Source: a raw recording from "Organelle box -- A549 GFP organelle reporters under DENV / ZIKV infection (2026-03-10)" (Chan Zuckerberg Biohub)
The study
Live A549 human lung adenocarcinoma cells, each well carrying one GFP-tagged organelle marker, were imaged in 3D every 6 h on a spinning-disk confocal under Dengue virus, Zika virus or no infection (two uninfected wells).

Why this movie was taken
It is one of 16 dengue fields (well C4) with this marker, in a collection that films several organelle markers under each condition; the same marker was filmed with Zika virus (well D4) and uninfected (wells A4, B4). Nobody chose it for what it shows. Left: GFP-tagged SLC3A2, a plasma membrane marker, as a maximum projection that may not span the cells' whole depth; gamma 0.7, and the brightest parts can saturate. Right: label-free phase, one plane, same field. Four frames at 0, 6, 12 and 18 h after the first; filming began a few hours after virus was added, dose not given. 0.353 µm per pixel in the record. No channel reports which cells are infected, cells can move, divide or detach unseen between frames, and bleaching, drift and focus are uncorrected.

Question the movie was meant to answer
Do the SLC3A2 signal, cell shape, cell number or phase texture change over 18 h in the dengue well, and does any change differ from the uninfected and Zika wells?

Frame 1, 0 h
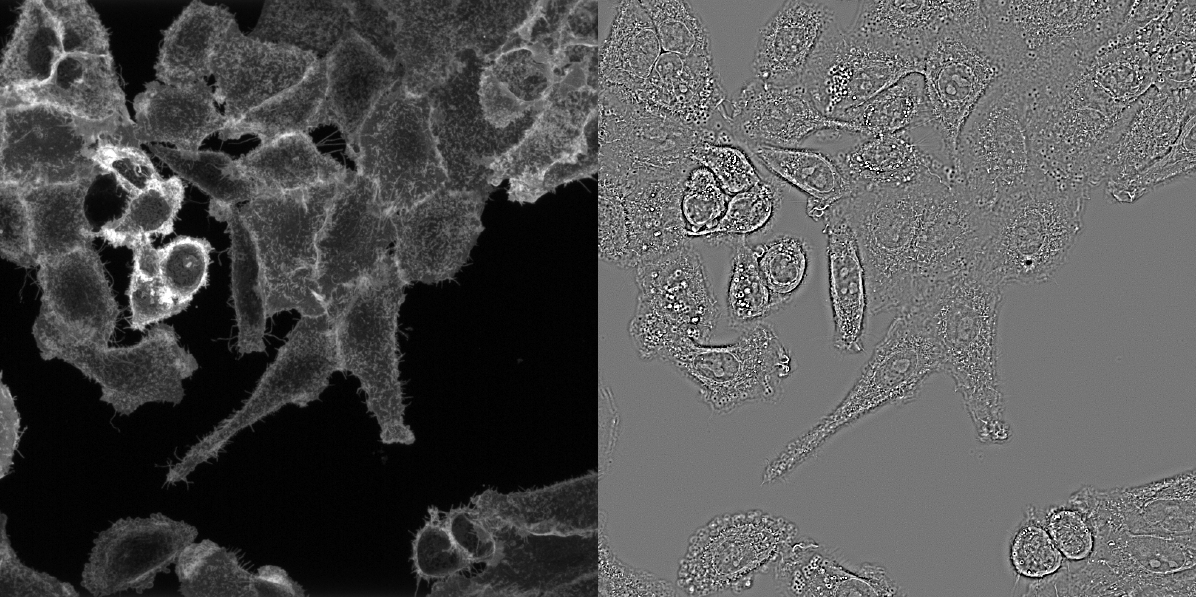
These A549 cells form a spread epithelial sheet with open margins, and a few hours after dengue was added most look well attached, with no clear sign of collective injury. SLC3A2 (CD98 heavy chain) is a single-pass glycoprotein that carries amino acid transporters such as LAT1 and xCT to the plasma membrane and also binds β-integrins, so the GFP tag outlines the cell surface. Here it marks short, microvillus-like ridges over the upper surfaces, fine filopodia or retraction fibres at free edges, and brighter seams where neighbouring membranes meet or overlap. Two cells at the sheet's margin extend long processes into empty substrate, one ending in a small ruffled tip, which suggests migration or incomplete retraction.

The cells already differ. A compact cluster within the sheet carries much stronger SLC3A2 signal, and its strong phase edges suggest tall, rounded cells; stacked membrane in the projection, higher expression or stress could each explain the brightness. A rounded pair apart from the main sheet may be recent daughters. Some cells contain coarse phase-dense granules or vacuoles.

Dengue replicates on ER membranes, so surface effects would probably be indirect. Without an infection reporter, none of these differences can be assigned to virus; this frame is the baseline.

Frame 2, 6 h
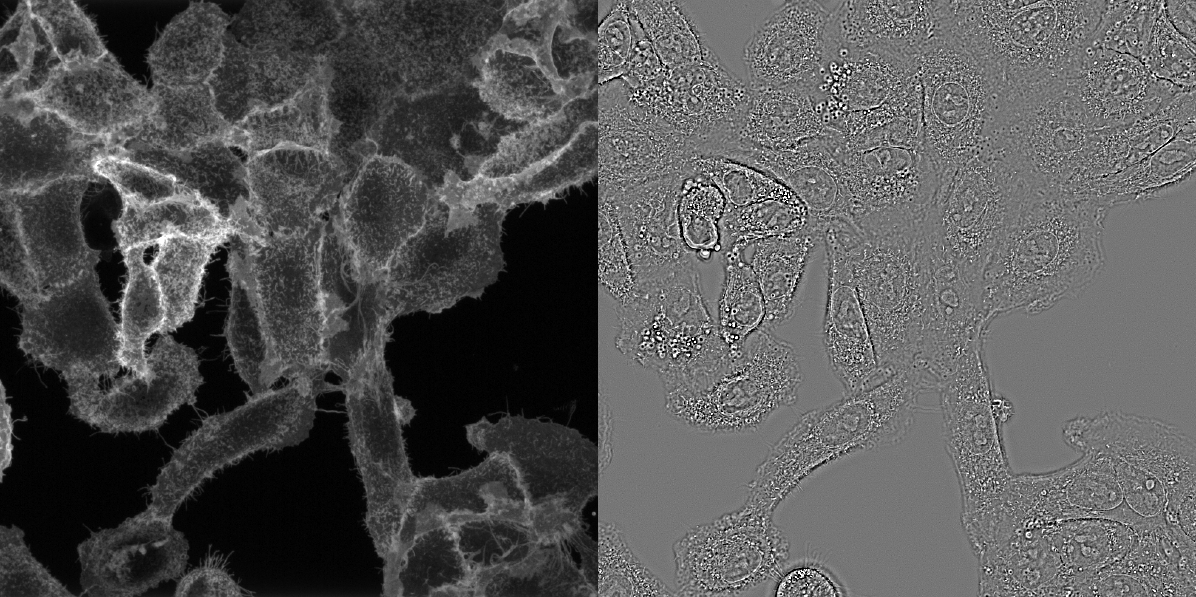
The sheet is still spreading and closing its gaps, with no collective injury visible: cells cover about 75% of the field, up from 64%. The two marginal cells, if they are the same ones, have migrated outward. Their nuclei lie roughly 23 and 33 µm farther from the sheet and each cell now meets cells beyond it, but only one has lengthened; the other has shortened slightly and broadened, as expected when a cell body follows its leading process. Thin membrane strands left between their rear ends and the sheet are probably retraction fibres, while smooth, ridge-free skirts look like lamellipodia. Where a rounded pair sat near the lower margin, spread cells now lie, consistent with daughters re-flattening, though six hours is too long to trace them.

The SLC3A2-bright cluster has also flattened and lengthened. Its signal is less intense but still above its neighbours', so stacked membrane explained part of the brightness and higher expression probably the rest. A strongly phase-edged body beside it is different: it lies in an SLC3A2-dark gap at both times and has stretched from about 22 to 26 µm, with small blebs along its edge, so it may be a weakly tagged, tall or ailing cell. Another cell has rounded at the lower edge, possibly for mitosis or detachment. None of this identifies infection.

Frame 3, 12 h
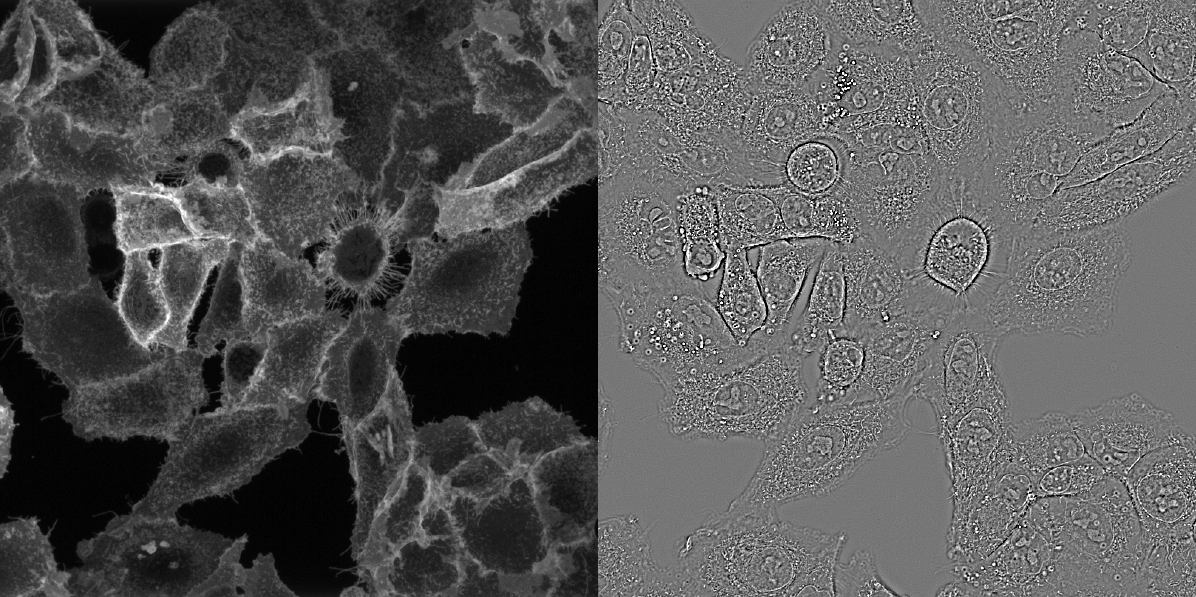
Several cells have pulled in from the sheet and rounded up, probably for mitosis in at least two, while their neighbours keep spreading. The clearest, in the middle of the sheet, now stands tall and phase-edged inside a halo of SLC3A2-lined retraction fibres. These membrane tethers mark where it was spread and still adherent; in other cultured cells they anchor the rounded cell and guide its spindle and later re-spreading [PMC7614879]. Its dim centre probably means its top lies above the projected depth, not that SLC3A2 was lost. A second, about 17 µm across, is just as round and also shows no nuclear outline. A third, smaller cell seems to keep a nucleus-like body, so mitosis is less certain there. None blebs obviously, but without a chromatin marker early detachment remains possible.

The cell rounded at the lower edge is gone from that spot, where flat cells now lie: re-spreading, division or departure all fit. The SLC3A2-bright cluster stays brighter than its neighbours, supporting higher expression, while flat cells at the sheet's left have dimmed by about 30% since 6 h. The dark-gap body persists, now about 32 µm long with a visible nucleus; it still carries blebs, but its survival makes rapid death unlikely. Collective injury is still absent, and rounding alone cannot be attributed to dengue.

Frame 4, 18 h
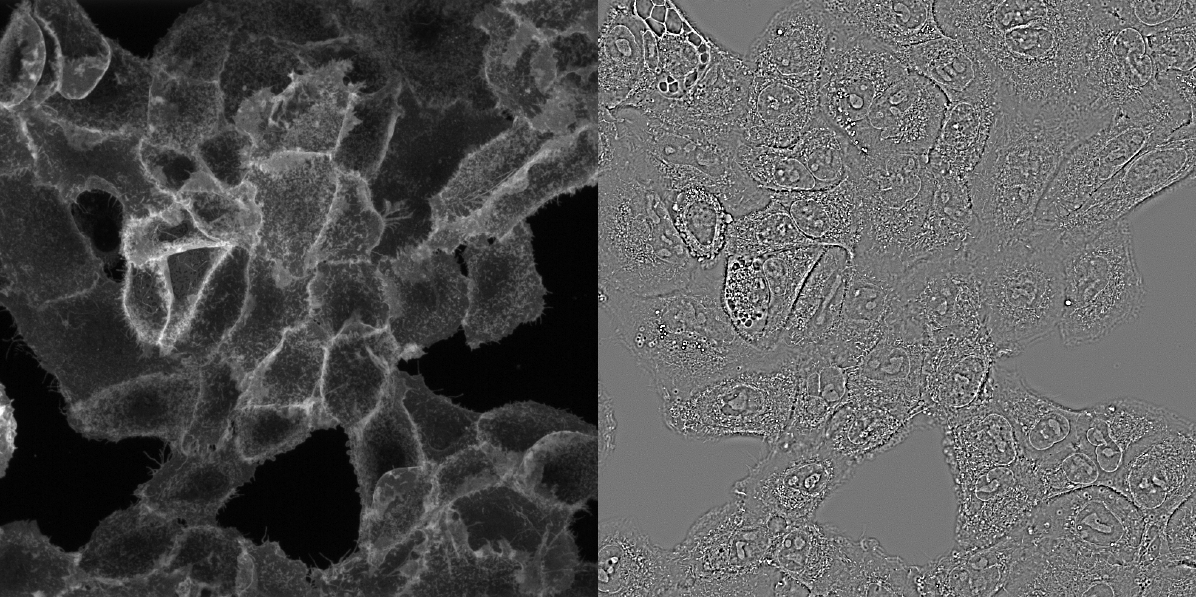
The sheet keeps growing, now covering about 85% of the field, and the rounding seen at 12 h proved transient. All three rounded cells are gone from their positions. Flat cells joined by SLC3A2-lined seams now cover the central site, and two neighbouring cells occupy the upper one. Mitosis followed by daughter re-spreading is the likeliest explanation at those two sites, although the divisions themselves fell between frames. The retraction-fibre halo has disappeared, as expected once spreading membrane refills that footprint.

What is new is vacuolation in two cells. One at the upper left has packed, clear compartments up to about 5 by 9 µm around its nucleus, and its surface has lost most of its ridges and bulges smoothly. One in the SLC3A2-bright cluster holds rounded vacuoles of about 3 µm. Neither set shows an SLC3A2-lined rim, which argues weakly against newly formed macropinosomes; swollen ER or endosomes remain possible. ER-derived vacuoles are known in Zika-infected cells [PMC6971992], but ordinary stress fits too. The cluster stays bright and the dark-gap body persists, now oval.

The field shows no collective loss of cells, and SLC3A2 still outlines the cell surface. Its signal per covered area has nevertheless kept falling, by about a tenth since 12 h and a fifth to a quarter since 0 h. Thinner spread cells, bleaching or less tagged protein could each cause that, and nothing here identifies infected cells.

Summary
A549 cells form an adherent sheet that fills open substrate by spreading, migrating and probably dividing. SLC3A2 carries amino acid transporters and partners β-integrins at the plasma membrane, so its tag shows how that membrane is arranged. It marks apical ridges, free-edge filopodia or retraction fibres, and seams where cells touch.

At 0 h the sheet had wide gaps, two long marginal processes, a compact SLC3A2-bright cluster and a rounded pair. By 6 h the marginal cells had migrated to meet cells across the gap, the bright cluster had flattened, and spread cells occupied the pair's site. At 12 h three cells were rounded, the central one ringed by retraction fibres. By 18 h flat cells filled those sites, consistent with mitosis and re-spreading for at least two, though no division was caught. Two cells then held conspicuous vacuoles. Most cells stayed attached, and no cell can be called infected.

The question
Partly. Covered area rose from about 64% to 85%, and nuclei from roughly 40 to 55, although migration into the field could contribute. Three uninfected fields and one Zika field also filled in, and rounded cells appear in uninfected fields too, so spreading and rounding are not dengue-specific. SLC3A2 stayed at the surface, but its median signal per covered area fell by about 25% in this field and in a second dengue field. In the uninfected fields and the Zika field it ended level with, or up to about 17% above, its start. Some cells dimmed far more than others, and one uninfected field spread as much without dimming, so uniform bleaching or spreading alone explains this poorly. It is still one dengue well, possibly with overlapping fields, and focus or illumination could differ. Phase texture changed mainly through vacuoles at 18 h. The Zika field also developed large vacuoles, as did one edge cell in the second dengue field; the uninfected fields showed nothing comparable. A flavivirus link is therefore possible but unproven, and vacuolation is not unique to dengue.

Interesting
First, SLC3A2 falls per covered area in both dengue fields but not in the others. Infection might lower its synthesis or surface delivery (low confidence); hepatitis C virus, a relative, instead raises it [PMC6195511]. Surface and total CD98 staining with dengue NS3, scored cell by cell across replicate wells, would test this.

Second, large vacuoles appear in two cells at 18 h without SLC3A2-lined rims. They may be swollen ER, as reported for Zika [PMC6971992], or endosomes; macropinosomes are less favoured but possible, since the projection may miss their rims. Dextran uptake, LAMP1 and ER markers, and dsRNA staining would separate these.

Third, SLC3A2 signal differs persistently between neighbours: the cluster region stays about 1.8 times brighter than the rest in all four frames, while the body in the adjoining gap stays dark. Bright groups also occur in uninfected and Zika fields, so inherited differences in expression or tagging are plausible (moderate confidence; the gap cell might instead lie outside the projection). Antibody staining for total CD98 plus lineage tracking would test this.

